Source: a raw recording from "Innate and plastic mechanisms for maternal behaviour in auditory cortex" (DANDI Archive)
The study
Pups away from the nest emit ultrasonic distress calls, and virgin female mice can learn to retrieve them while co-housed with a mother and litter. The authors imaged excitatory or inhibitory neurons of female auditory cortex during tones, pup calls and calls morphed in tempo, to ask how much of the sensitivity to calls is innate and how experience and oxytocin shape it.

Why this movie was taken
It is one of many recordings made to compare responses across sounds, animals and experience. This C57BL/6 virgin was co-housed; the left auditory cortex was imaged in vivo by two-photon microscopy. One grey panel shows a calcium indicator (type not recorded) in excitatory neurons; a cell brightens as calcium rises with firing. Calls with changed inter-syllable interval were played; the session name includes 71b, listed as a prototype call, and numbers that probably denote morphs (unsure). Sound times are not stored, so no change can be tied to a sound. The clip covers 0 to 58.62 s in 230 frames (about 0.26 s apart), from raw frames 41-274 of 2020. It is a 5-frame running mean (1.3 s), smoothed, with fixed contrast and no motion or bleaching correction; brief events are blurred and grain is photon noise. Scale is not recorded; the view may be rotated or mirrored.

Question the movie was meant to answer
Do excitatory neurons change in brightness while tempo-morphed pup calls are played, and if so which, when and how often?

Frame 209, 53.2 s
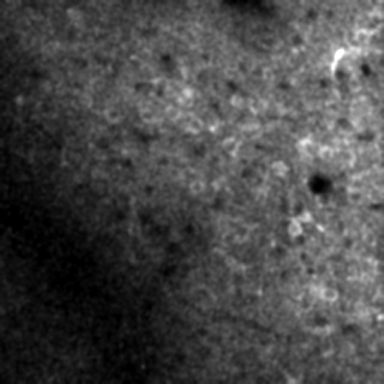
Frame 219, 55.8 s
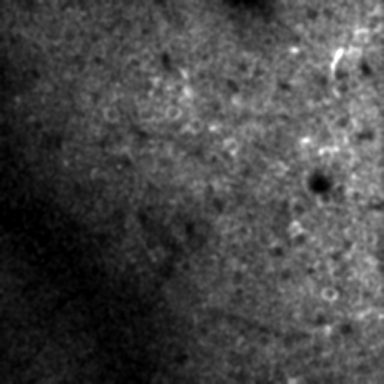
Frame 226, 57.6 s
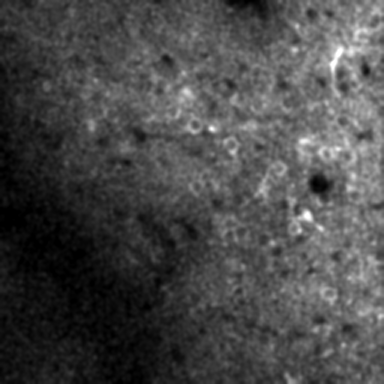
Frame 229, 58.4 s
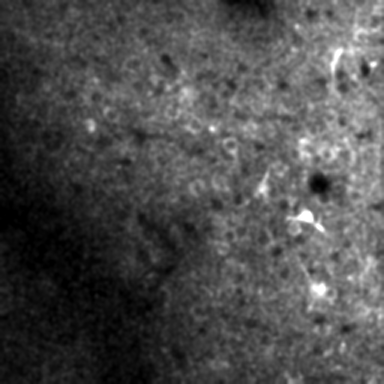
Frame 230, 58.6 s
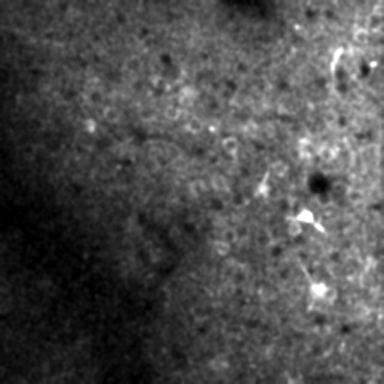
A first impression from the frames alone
A small group fires together, then again within about 4 s with more cells and greater brightness. Seen: the pair and, weakly, the tapered cell peak near 54.0 s and go dark by 55-55.8 s. From 57.1 s the same cells return much brighter, and a distant flank cell and corner profile join with onsets staggered over about a second. Inference: this could be a recurring ensemble with facilitated second recruitment, a graded response to successive sounds, or arousal-driven gain. Scattered positions and a matching plane when the cells are dark argue against focus alone. Saturation hides the true amplitude, and the decay is not seen.

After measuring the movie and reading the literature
Two neurons light up together twice, stronger second
In a mouse's hearing cortex, two neurons lit up together, went quiet and lit up again about four seconds later, brighter and joined by two cells that had stayed dark the first time, but one repeat cannot show whether they form a lasting group or what drove them.

No test of cause is possible here: sound times and behaviour are not stored, and only 58.6 s of the recording is available. The one cause-related test I could run, for a field-wide drive, came out against it for the first event.

What is seen is real. Two neurons, A and B, show no event for 53 s, brighten on the same frame, peak at 54.0 s (14.6 and 11.3 robust SD) and return to baseline. A brightens again from frame 223, B from 226, reaching 22.2 and 19.7 SD at the last frame. The second rise is at least 1.6 to 1.8 times the first; clipping hides its true size and no decay is seen. D and E fire only the second time. C is below threshold in the first event. So 2 of 5 cells clearly repeat, once.

Focus does not explain the pattern: tissue in the dark gap matches both events about as well as other late windows match each other, and neighbouring cells stay sharp. Drift after 41 s could have contributed to the earlier silence. The five-frame mean cannot create two events separated by baseline, but it blurs onset order and stretches rises. The excerpt cuts off the second event.

Is it an ensemble? A and B align in 2 of 2 events, more than any of 229 circular shifts gives, but they were selected for doing so. Against it: in 2 of 2 other movies of this field the pair does not fire together; B never exceeds 2.5 SD. D fires three times in one and E once in the other without the pair. C has 4 solo peaks in this clip, 2 above 4 SD. The order differs between the two events.

Is it gain or arousal? With cells masked, background does not rise appreciably at the first event, and 0 of 8 other background peaks recruit A or B. At the second event it rises 7.6%, though the dark corner rises 5.5%. An arousal account is therefore weak.

The best remaining reading, inferred, is a transient input shared by A and B, arriving twice with unequal strength and catching D and E only once. Whether it was a call or spontaneous cannot be told. Priming by the first event rests on a single unequal pair.

The nearest opened paper, PMC6017807, already describes small co-firing sets that reappear in auditory cortex; only this example is new. The record does not mention it and the paper could not be opened. The full recording with its sound log would show whether A and B keep pairing, whether A leads, and whether second events are usually larger.

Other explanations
(1) Recurring ensemble with facilitated second recruitment: about 10%. For: A and B aligned in 2 of 2 events; second larger. Against: only 2 of 5 cells clearly repeat, 0 of 2 same-field movies, order not repeated, C, D and E fire without the pair.
(2) Arousal or field-wide gain: about 10%. For: broad background rise at the second event; somewhat more motion after 41 s. Against: no rise at the first event; 0 of 8 other background peaks recruit A or B; A and B background correlation -0.09 and -0.03 in frames 1-205.
(3) Coincidence: about 15% for C, D or E joining, about 5% for A-B. For: C has 4 solo peaks; only one repeat; ROIs selected from the event. Against: shift nulls.
(4) Focus or drift: about 3% for the on-off-on pattern. For: up to 3 px drift from 41 s and lower match to the early plane, so a plane change could contribute to the earlier silence of A and B. Against: the dark gap matches both events about as well as other late windows match each other; neighbouring rings stay sharp.
(5) Running mean and clipping: cannot create two events separated by a return to baseline. They stretch rises, blur onset order to about +/-2 frames and hide the true ratio.
The remaining few per cent is unassigned.

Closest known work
Nearest opened: PMC6017807 (passages), See 2018, coordinated ensembles in anaesthetised rat A1; about 72% match between spontaneous and evoked ensembles; about 23% of neurons in several. Same: small sets that fire together and reappear. Differs: electrophysiology in 10 ms bins, many events. Left as new: only one example of an unequal second event with two added cells, not a new principle.
PMC8376248 (passages): two-photon ensembles in mouse visual cortex, circular-shift tests; some stable, some found in one session. Differs: area, many repeats.
PMC12685297 (passages): states that repeats of one sound recruit differing sparse co-tuned subsets in mouse auditory cortex; would allow partly different members in two events. Differs: tones at known times.
Abstract only: PMC9534770, sound-evoked and distinct ongoing assemblies in awake auditory cortex; PMC13326863, movement-related activity; PMC6737089, avalanches in mouse A1. PMC10372447: opened, only the abstract passage returned. PMC8387235: opened, only a citation of the source paper found.

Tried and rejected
My earlier field-wide-drive reading: an unmasked background trace rose with both events (414 to 432, 405 to 457 raw units), but with cells masked the first rise vanished, so it is withdrawn. Focus or lateral drift as the cause of on-off-on firing: rejected, not fully for the earlier silence. Splice or scaling: rejected, contrast is fixed and rises are graded. Fixed order: rejected. C as a faithful member: rejected. Group recurrence in same-field movies: 0 of 2; the same measurement does find D (z 27) and soma W there, so it can detect events. Vessel cell V was first measured at a misplaced ROI (sheet title strip); corrected, V and W flash together in this clip at frame 158 and in rec_15980534 at frames 39-43, so another pair co-fires across recordings, once in each.

